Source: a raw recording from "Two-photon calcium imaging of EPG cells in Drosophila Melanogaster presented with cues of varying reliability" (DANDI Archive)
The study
The authors image EPG neurons, the head-direction (compass) cells, in head-fixed Drosophila walking on an air-supported ball with visual and/or wind cues, and ask how cue reliability shapes the head-direction signal and how cues are combined and learned.

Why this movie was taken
One of many recordings with a closed-loop visual cue (moving with the fly's own turns) whose contrast changes every 200 s. Adult female, fly 10, 60D05/GCaMP7f; GCaMP7f brightens with calcium, a proxy for activity. The protocerebral bridge, a row of glomeruli in which each half maps the full circle of directions, runs across the frame. Top: two-photon fluorescence, mean of 14 planes. Bottom: same view, rise above each pixel's 20th percentile in this clip, more smoothed; leftover brain movement also shows. Dim stripe until 19.8 s, then bright stripe to the end. Recorded heading (sampled every 1.5 s) stays between -41 and 71 degrees until 51 s, is -117 at 52.5 s, then nearly constant. Clip 0 to 59.46 s, 157 frames, about 0.38 s apart, each averaging 3 volumes; depth is lost. In-plane motion corrected; bleaching not corrected. Contrast fixed; scale not recorded; picture rotated, possibly mirrored.

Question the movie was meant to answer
How is EPG activity distributed along the bridge over time, and does it change with the fly's turns or with the stripe's contrast?

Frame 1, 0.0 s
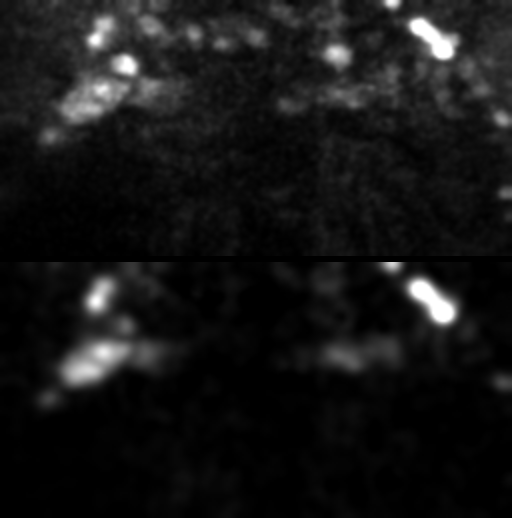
EPG neurons are the fly's compass cells. Each has its dendrites in one wedge of the ellipsoid body, out of view here, and sends an axon to one glomerulus of the protocerebral bridge. In other work, local excitation and broad inhibition keep one group of neighbouring EPG neurons active, and this bump moves as the fly turns. Turning signals push it, while visual input through inhibitory ring neurons anchors it to landmarks. Because each half of the bridge maps the full circle, one heading should produce two bumps, one per half. The experiment asks how firmly a stripe holds the bump when it is dim, and then when it becomes bright at 19.8 s.

Under the dim stripe, the EPG population already holds a localized heading signal. GCaMP7f is strongest in outer glomeruli of one half, with a weaker zone in inner-to-middle glomeruli of the other; both stand above their own baselines, with a quiet stretch around the midline between them. That spacing fits paired bumps, although their unequal strength could reflect uneven expression or depth. The compact bright spots above the bridge are probably EPG cell bodies; the saturated pair is also raised above baseline, so those cells may be active, though brain movement could contribute.

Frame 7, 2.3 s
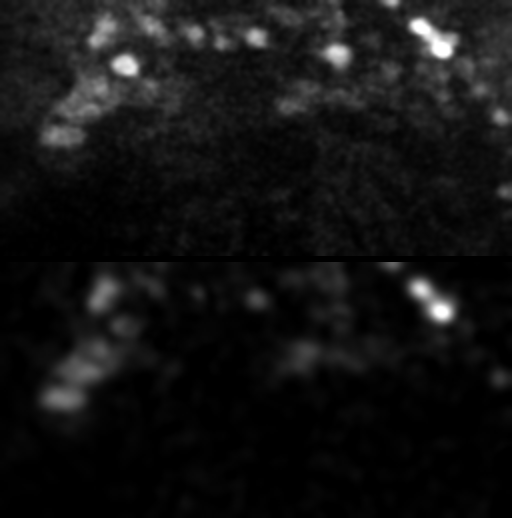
The heading signal is moving from one set of EPG neurons to their neighbours, and it weakens as it goes. In the stronger half, GCaMP7f fades in the outer glomeruli that led at the start, while the outermost one brightens from about 1.1 s and is the most active by 2.3 s. In the other half, the weaker zone shifts toward the midline. Both bumps therefore move the same way along the bridge, as expected if each half carries a copy of one circular map. This supports the paired-bump reading and argues against bleaching or simple brain movement.

A turn probably drove this, with rotation-signalling neurons exciting the next EPG cells while inhibition quiets the previous ones: recorded heading rises from -4 degrees at 1.5 s to 29 at the next sample, 3 s. GCaMP7f decay may blur the handover. The cell-body pair above the fading glomeruli dims with them, and another nearer the midline brightens at the end, possibly a newly recruited cell. The stripe is still dim, so contrast did not cause the shift.

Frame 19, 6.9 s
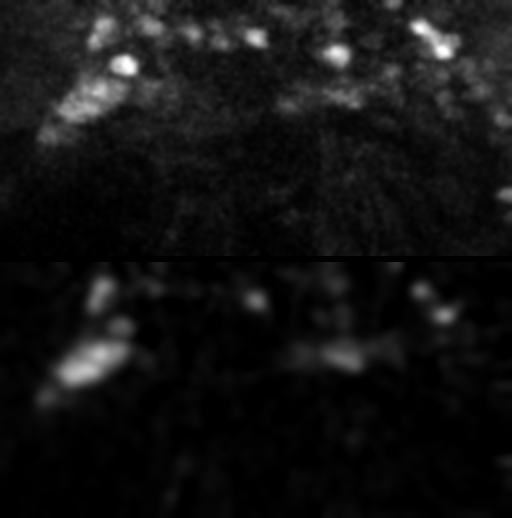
The EPG bump now travels back along the bridge and strengthens. For about two seconds the same EPG neurons hold it, with the outermost glomerulus of the stronger half still active at 4.6 s. That glomerulus then fades sharply by 5.3 s, while its inward neighbours take over and become clearly brightest by 6.9 s. In the other half, GCaMP7f shifts away from the midline over the same step. Both bumps again move the same way along the bridge, opposite to the earlier shift, which further supports one circular map copied in each half.

A turn in the opposite direction probably drove most of the return. Recorded heading holds at 41 degrees at 4.5 and 6 s, while the bump holds, and falls to -1 degrees by the next sample at 7.5 s. The first step at 5.3 s comes before that fall appears in the record, so a brief turn between samples, or drift under a weak cue, is possible there. The late rise in both halves suggests stronger drive to the bump. In other work bump amplitude increases with turning speed (PMC5440168); contrast cannot explain it, because the stripe is still dim. The cell body near the midline stays bright to 5.3 s, then dims, as if its cell is leaving the active group.

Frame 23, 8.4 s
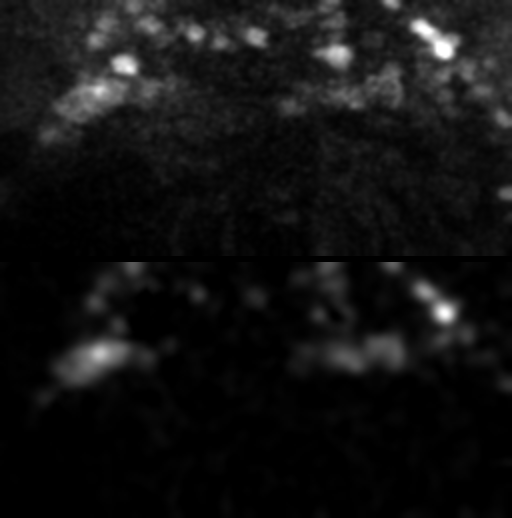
The EPG bump keeps travelling in the direction of its return, now more gradually, as activity passes from one set of neurons to the next. In the stronger half, GCaMP7f falls in the outer glomeruli, so the peak now lies at the inner end of the active zone and a faint rise appears in the next glomerulus toward the midline. In the other half, the neighbour farther from the midline brightens briefly at 7.2 s, falls back at 7.6 s, then climbs to match the earlier peak by 8.4 s. Two neighbouring groups sharing activity probably place the heading between their preferred directions, though slow GCaMP7f decay could prolong the overlap.

The lower peak in the stronger half suggests that the drive inferred at 6.9 s was short-lived. Cell bodies above that half and near the midline dim, while a pair lateral to the weaker half brightens steadily, consistent with different EPG cells being recruited. Recorded heading barely changes between 7.5 and 9 s (-1 to 4 degrees), so this last creep, about a third of a glomerulus, is more likely settling or drift than a sustained turn.

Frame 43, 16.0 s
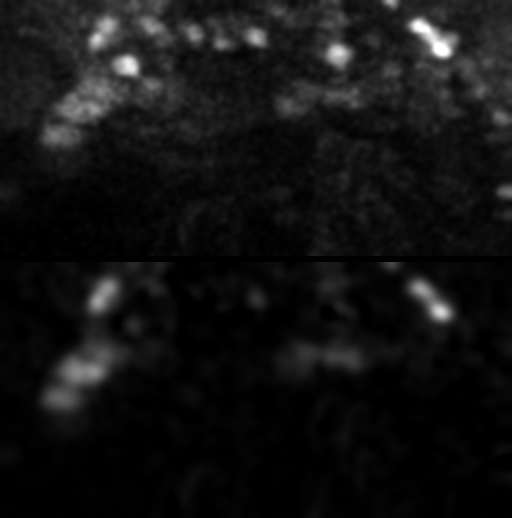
The EPG bump swings to and fro over a limited stretch of the compass. Around 11.1 s activity spreads toward the outermost glomerulus of the stronger half and toward the midline in the other. By 12.2 s it has reversed: neurons one or two glomeruli nearer the midline join the stronger bump, which is broad and bright by 13.3 s. Those inner neurons then fall quiet by 14.9 s, and the outermost glomerulus is recruited by 16.0 s, while the other half's lateral glomerulus fades and activity moves toward the midline. The two bumps again shift together, as in the first excursion.

Alternating turns probably push the bump, because its two main swings match the record. The inward extreme near 13.3 s comes with the lowest heading so far, -41 degrees at 13.5 s, and the outward return with a rise to 35 degrees at 15 s and 68 at 16.5 s. The activity centre moves only about one glomerulus, roughly 50 degrees of the map, for that heading swing of about 110 degrees, so the bump may be tracking with reduced gain. The spread at 11.1 s has no matching turn in the record, and drift or brain movement could explain it. The broad phase may be a heading between wedges, or a quick sweep blurred by GCaMP7f decay. The cell-body pair above the outer glomeruli brightens from 12.2 s, while the pair lateral to the weaker half dims by the end, consistent with one EPG group replacing another.

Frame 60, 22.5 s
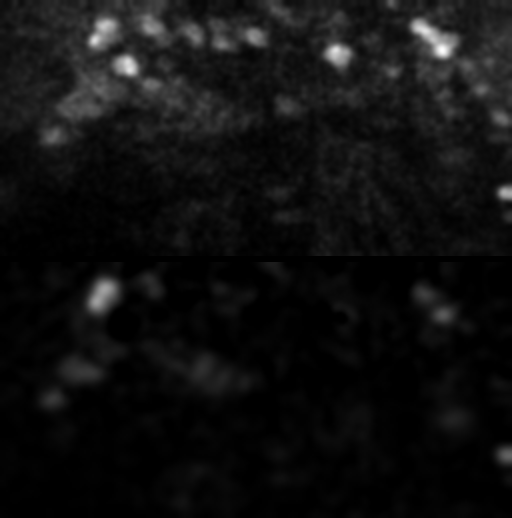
The EPG bump makes one more small swing, then leaves its outer neurons abruptly. In the stronger half the outermost glomerulus leads at 16.8 s, yields by 17.5 to 17.9 s to its inward neighbour, whose GCaMP7f nearly doubles, and is recruited again by 18.7 s. Recorded heading falls from 68 to 10 degrees and rises to 28 over the same seconds, so turns probably drive it. The bright stripe at 19.8 s brings no immediate jump or gain; GCaMP7f instead weakens a little, and the partner zone in the other half, already fading, nearly disappears by 21.0 s.

From 21.7 s the outer bump collapses, to a remnant by 22.5 s, while a broad, weak zone appears in the glomeruli nearer the midline. It shows first around the middle of that half and then peaks farther in. The other half's inner-to-middle zone goes quiet as a faint patch appears at its lateral end, so both copies again relocate together.

The move covers about three glomeruli or more, but recorded heading only rises from 15 to 50 degrees between 21 and 22.5 s, less than one glomerulus' worth. A turn alone is therefore a poor explanation. Stronger visual input through ring neurons could be pulling the bump to a new landmark-anchored position about two seconds after the switch, or a weakening bump may have slipped; one event cannot separate these. The remnant is partly slow calcium decay. The cell bodies above the outer glomeruli dim less than the glomeruli, probably because somatic calcium clears slowly.

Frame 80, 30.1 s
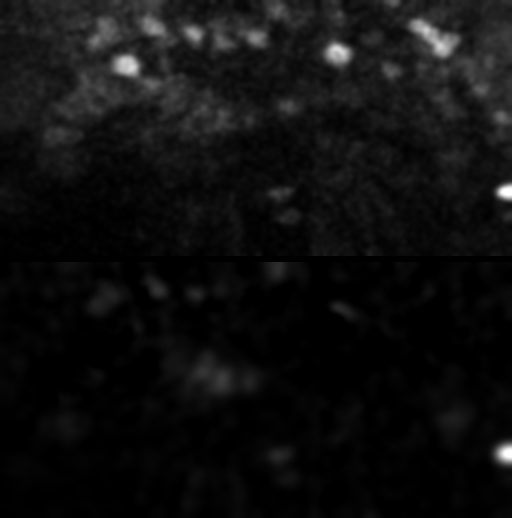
The EPG population completes the handover and then holds a new place on the map. In the stronger half, the outermost glomerulus brightens briefly at 23.6 s and is nearly quiet by 25.2 s. Activity then stays in the inner glomeruli, its peak wavering by about one glomerulus. The other half's lateral zone is clearest from 26.3 s and near 29.3 s, and persists weakly.

The fly's heading did not move with it. From 24 to 28.5 s recorded heading lies between 9 and 27 degrees, about where it was at 18 to 21 s, yet the bump sits more than three glomeruli from its earlier position. The alignment between bump and heading has therefore shifted by roughly 150 degrees, so this is a realignment of the compass rather than a report of a large turn. The bright stripe could have re-anchored the bump through ring neurons, or it could have slipped while weak; in other work bump and heading can shift relative to each other (PMC5440168). Because each half is circular, its outermost and innermost glomeruli represent nearby directions, so the bump could have crossed that seam. The first inner activity lay toward the middle, though, which leaves a sweep or jump through the middle equally possible.

GCaMP7f remains weak despite ten seconds of bright stripe, so contrast gives no visible gain. Resting fluorescence is also lower in these inner glomeruli, so less indicator could explain part of it, and reduced walking could too. The cell-body pair above the abandoned outer glomeruli dims slowly, consistent with lingering somatic calcium. A far-lateral soma beyond the weaker half brightens steadily, probably an EPG cell joining the active group, though brain movement could contribute.

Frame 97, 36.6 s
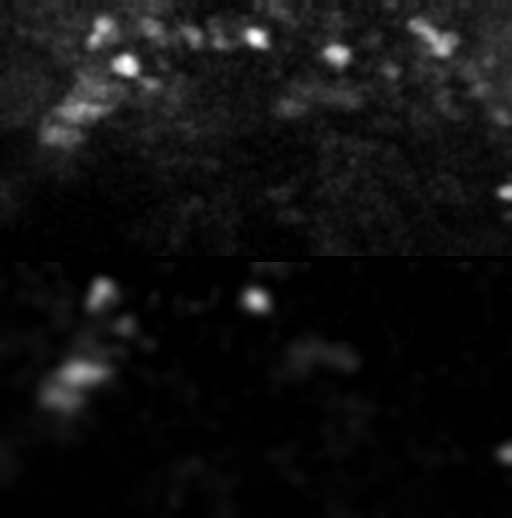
The EPG bump crosses the seam of the circular map, hesitates, then settles among the outer neurons it held earlier. In the stronger half, inner glomeruli fade by 32.4 s and the outermost lights up by 33.2 to 33.5 s. Inner activity returns weakly at 33.9 to 34.7 s, then the outermost is active again at 35.4 s. No clear bump appears in the glomeruli between, so wraparound is the better reading of this crossing, although a fast sweep could be missed. By 36.6 s the bump has moved inward from the outer end and strengthened, while its partner re-emerges near the midline in the other half.

Turns probably drive this, hesitation included, because every reversal matches the record: heading falls from 70 to 34 degrees between 31.5 and 33 s, rises to 47 at 34.5 s, then falls to 16 at 36 s. Falling heading had also taken the bump inward along the bridge under the dim stripe. The stripe stays bright throughout, so contrast alone cannot explain the late gain; faster walking or higher expression in these glomeruli could.

The soma near the midline brightens with the outermost glomerulus, as at 2.3 s, so its axon may end there; it stays bright at 34.3 s, consistent with slow somatic calcium clearance. The far-lateral soma dims as its presumed group falls quiet.

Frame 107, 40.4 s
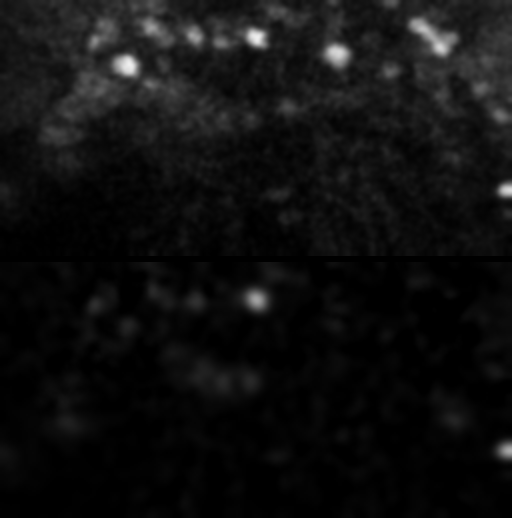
The EPG bump weakens, then slips back across the seam of the circular map. In the stronger half, the peak first moves one glomerulus outward by 37.4 s as the other half's partner fades near the midline. Outer activity collapses by 38.5 s, when faint zones appear in the inner glomeruli and at the other half's lateral end. The outermost region revives weakly at 39.3 to 39.6 s before the inner zone leads at 40.4 s. Outer neurons again give way to inner ones, as at 22.5 s, now without a contrast change, so the stripe's switch need not have caused the first.

A small turn probably contributes: recorded heading rises from 17 degrees at 37.5 s to 42 at 40.5 s, the direction that takes the bump outward. The bump moves about two glomeruli for that 25-degree change, however, so drift is probably added, perhaps because a weak bump is easily displaced. Inner glomeruli are dim on both visits, in keeping with their lower resting fluorescence; the weak outer revival suggests that drive has fallen too, perhaps with slower walking.

The soma pair above the outer glomeruli dims only after 38.5 s, lagging its presumed axons. The far-lateral soma brightens again with the inner group, supporting its assignment, and two small somata nearer the midline brighten weakly from 39.3 s.

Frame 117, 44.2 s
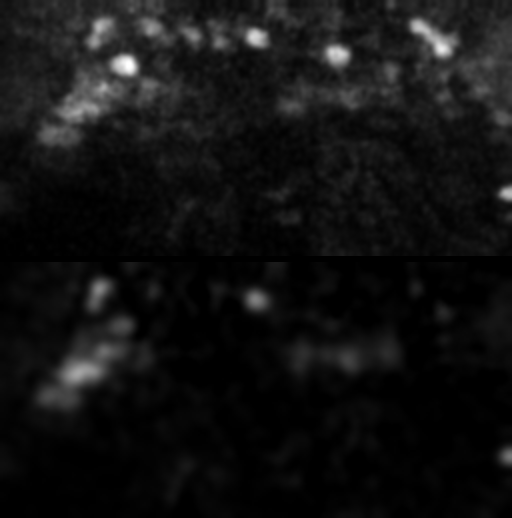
The EPG bump idles at low activity near the seam of the circular map, then ignites among the outer neurons. Until 43.5 s GCaMP7f is barely above baseline: the inner glomeruli of the stronger half fade by 42.3 s as the outermost region rises weakly, both are faintly active at 43.1 s, and the inner ones briefly lead at 43.5 s. By 44.2 s the outer glomeruli are bright, with the peak just inward of the outermost, and a partner band appears in the other half from near the midline to its middle.

Even the outermost glomerulus is now brighter than at 43.1 s, so expression alone cannot explain the change: drive to the network has probably risen. Recorded heading changes little, from 44 degrees at 42 s to 30 at 43.5 s and 32 at 45 s. That is the right direction for an inward move but small, so a walking bout, arousal or a brief turn between samples is likelier than a large turn. The stripe was already bright, so contrast did not trigger it. The broad bump may include a sweep blurred by calcium decay.

The soma pair above the outer glomeruli brightens with them, after lagging on their decline, as fast calcium entry and slow clearance would predict. The far-lateral soma dims slightly as the inner group quiets.

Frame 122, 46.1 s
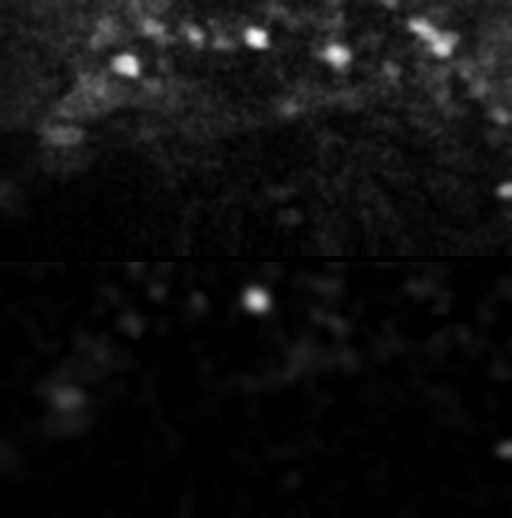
The burst of EPG activity is short-lived: the bump loses amplitude while its remaining activity slides outward toward the seam of the circular map. In the stronger half, GCaMP7f falls steadily from 44.6 s. The glomeruli just inward of the outermost, which led at 44.2 s, fade most, leaving the outermost as the weak peak by 45.7 to 46.1 s. The partner band in the other half is almost gone by 45.0 s and returns only as a faint trace.

The extra drive at 44.2 s was therefore brief. Recorded heading shows no net turn around it (30 degrees at 43.5 s, 32 at 45 s), so a short walking bout, or a turn undone between samples, is possible. The later outward slide fits the slight rise to 43 degrees at 46.5 s. Part of the slow fade is likely GCaMP7f decay after firing dropped. The bright stripe alone again does not keep the bump strong.

The soma pair above the outer glomeruli stays bright until 45.0 s and then dims, lagging its presumed axons. The soma near the midline instead brightens through 46.1 s, although the outermost glomerulus only persists rather than brightening, so any link between them is loose.

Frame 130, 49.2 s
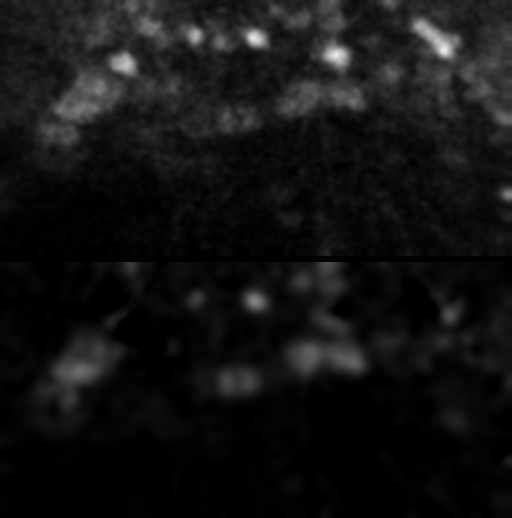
The EPG bump revives and moves inward from the seam, then activity abruptly becomes broad and hard to read as a single heading. GCaMP7f lingers weakly in the outermost glomerulus of the stronger half to 46.9 s. From 47.3 s the glomeruli just inward take over, and they strengthen to 48.8 s. The partner zone reappears alongside, and its peak shifts away from the midline by 48.8 s, so the two copies again move together.

At 49.2 s the inner glomeruli of the stronger half light up within one frame while the outer ones are only slightly weaker, and the partner zone widens. Two distant groups active in one half probably reflect a rapid sweep or jump, blurred by frame averaging and slow calcium decay, or a transient loss of inhibition. Brain movement is evident at the somata, so depth shifts may contribute.

The bright stripe did not change. Recorded heading is flat from 46.5 to 48 s (43 and 41 degrees), so the revival is more likely walking or arousal than a net turn. It then rises to 71 degrees by 49.5 s, the direction that takes the bump outward over the seam, so a turn may have begun the change at 49.2 s. The soma near the midline dims after 47.3 s as the outermost glomerulus quiets.

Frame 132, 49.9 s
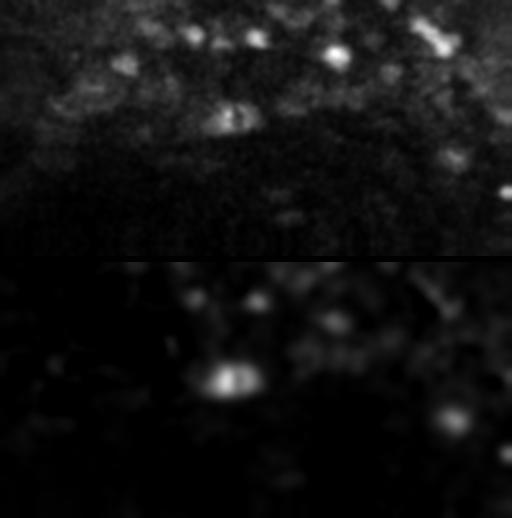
The compass network resolves the ambiguous state at 49.2 s into one heading, held by EPG neurons on the far side of the map's seam. The outer glomeruli of the stronger half fall almost to baseline by 49.6 to 49.9 s, while the inner ones strengthen into a compact, bright bump. In the other half, the inner-to-middle zone fades and the lateral end lights up. Both copies switch together and the glomeruli between stay quiet, which favours wraparound and makes the 49.2 s frame mostly a blurred handover rather than lost inhibition.

A turn across the seam probably drove this, with inhibition silencing the former group: recorded heading rises from 41 degrees at 48 s to 71 at 49.5 s, the highest of the clip and the direction that takes the bump outward. The bump moves two to three glomeruli for that 30-degree change, so the turn may have tipped a loosely held bump, or overshot between samples. The stripe is unchanged.

The inner glomeruli are now several times brighter than on earlier visits, which suggests stronger drive. Brain movement peaks in this same frame, however, and even a soma with little tie to the bump dims by nearly half above the outer glomeruli. A depth shift may therefore exaggerate both the inner gain and the outer loss, and the dimming of the soma pair there is not evidence about its axons. The far-lateral soma brightens with the inner group, as before.

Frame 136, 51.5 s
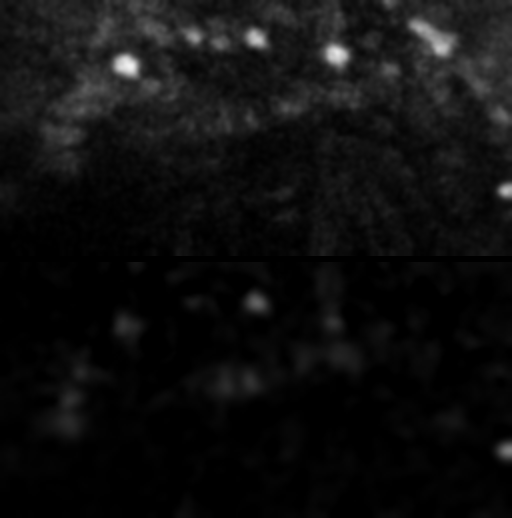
The EPG bump loses its drive among the inner neurons of the stronger half, and weak activity then reappears across the seam. GCaMP7f there falls step by step from 49.9 to 51.5 s, in parallel with the other half's lateral end, and the remnant's balance tips slightly toward the midline. The outermost region of the stronger half shows a trace at 51.1 s and several faint patches at 51.5 s, when the other half's inner-to-middle zone also returns. Both copies therefore appear to be switching together again.

Recorded heading hardly moves while the bump fades (71 degrees at 49.5 s, 65 at 51 s), so the loss is of amplitude rather than position. The fall, to about a third in each second, is slow enough to be largely GCaMP7f decay after firing dropped; tissue settling back after the brain movement could add to it. The weak new activity may mark the onset of the large turn recorded between 51 and 52.5 s; the stripe is unchanged.

The soma above the outer glomeruli and the one near the midline both brighten from about 50.7 s. The first starts before the outer glomeruli revive and resembles recovery from the brain movement, so neither rise is good evidence that these cells have joined the active group.

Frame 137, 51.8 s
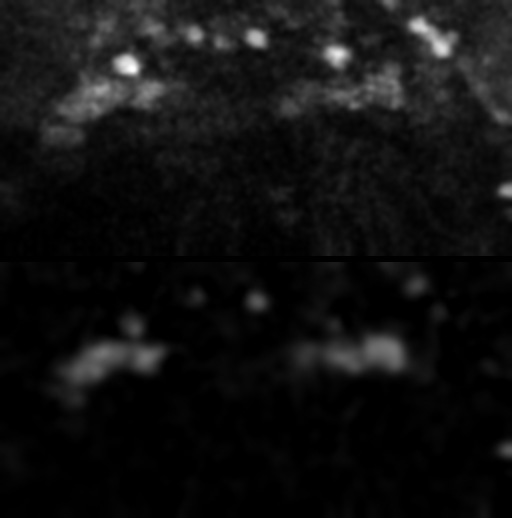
The EPG bump crosses the seam and sweeps inward through the outer half of the map, gaining strength as it goes. Within one frame, GCaMP7f in the inner glomeruli of the stronger half falls to baseline, while a broad band lights up from near the outer end toward the middle, leaving the outermost patches weak. In the other half, activity spreads from near the midline and peaks several glomeruli farther out. Both copies therefore advance the same way along the bridge.

This is probably the large turn recorded between 51 and 52.5 s, with rotation signals recruiting successive EPG groups; it strengthens the reading of 51.5 s as the turn's onset. Each band's unusual width probably reflects several headings averaged into one frame plus slow indicator decay, rather than a truly wider bump. Faster rotation could also explain the gain, since stripe contrast is unchanged.

The soma pair lateral to the weaker half brightens modestly, as at 8.4 s when activity also moved away from the midline.

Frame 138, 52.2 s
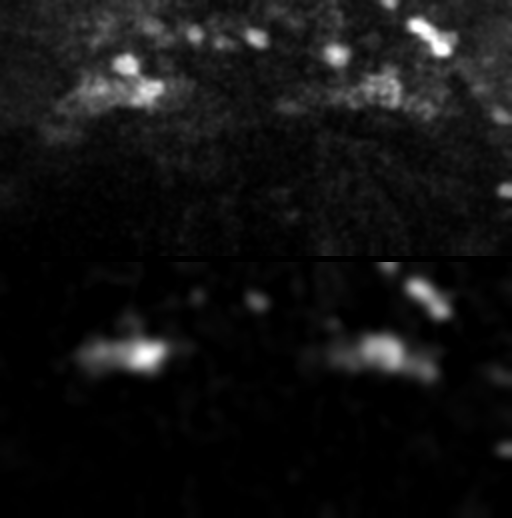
The EPG bump continues its sweep through the middle of the map and sharpens as it advances. In the stronger half, GCaMP7f drains from the outer glomeruli while the leading group nearer the midline becomes clearly brightest. In the other half, activity near the midline fades, the previous peak strengthens, and its lateral neighbour is newly recruited. Both copies therefore move on together, each with a bright front and a fading tail.

The large turn recorded by 52.5 s probably still drives this, with rotation input exciting the leading EPG neurons while inhibition silences those behind; the tail is probably partly slow indicator decay. The higher peak may mean that the bump is slowing and spending longer over one group, or that turning adds drive. The stripe has not changed.

The soma pair lateral to the weaker half now brightens strongly, supporting its link to that half's middle-to-lateral glomeruli, though brain movement may contribute.

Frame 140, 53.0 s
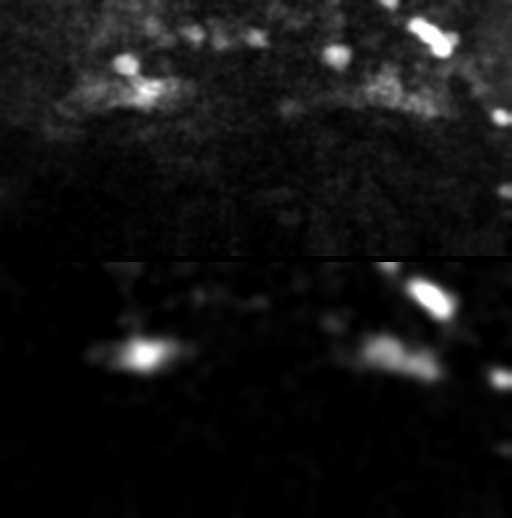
The EPG bump stops sweeping and settles at a new heading in the middle of the map. In the stronger half, the leading glomerulus keeps the peak while the outer tail drains away, and a weaker flank develops toward the midline. In the other half, the trail near the midline disappears and the lateral neighbour climbs nearly to the level of the slightly fading earlier peak. Both copies thus complete the last small step together, probably onto a heading between two wedges.

This fits the recorded heading, which is nearly constant from 52.5 s, and supports my suggestion that the bump was slowing at 52.2 s. Recurrent excitation, perhaps helped by the bright stripe, could hold it there, while clearing calcium and inhibition erase the trail.

The soma pair lateral to the weaker half keeps brightening after the bump stops, consistent with slow somatic calcium build-up. A more lateral soma also brightens, probably another recruited cell, while another far-lateral soma and the one near the midline fade.

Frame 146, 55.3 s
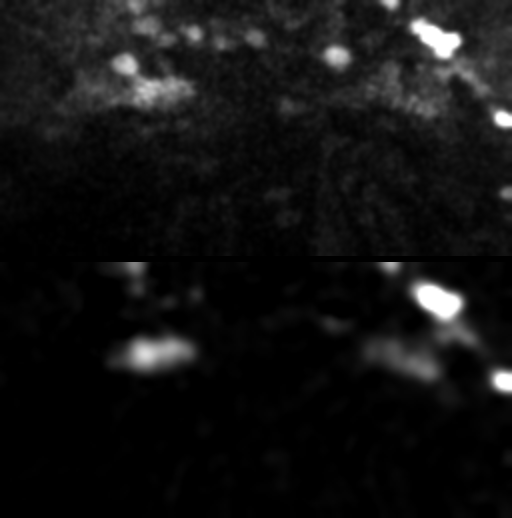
The EPG bump has stopped jumping but still creeps onward in the direction of the last sweep, losing some amplitude. In the stronger half, the leading glomerulus dims by about a quarter while its neighbour toward the midline strengthens from about 53.7 s to roughly two thirds of its level. In the other half, the glomerulus nearer the midline fades by half and its lateral neighbour, fading less, becomes the peak. Both copies therefore shift together by up to half a glomerulus, so calling the heading settled at 53.0 s was slightly premature.

Recorded heading is nearly constant, so this is probably slow drift of the network, late correction by the bright stripe, or a turn too small to stand out. The fall in amplitude is partly the transient of the sweep dying away, with less turning drive; the bump remains as strong as in the first twenty seconds, so the end of turning has not silenced it.

The soma pair lateral to the weaker half stays saturated as its lateral end brightens relative to its neighbour, and a thin process beside it lights up from 53.7 s, probably a neurite of the newly recruited EPG cells; brain movement may contribute.

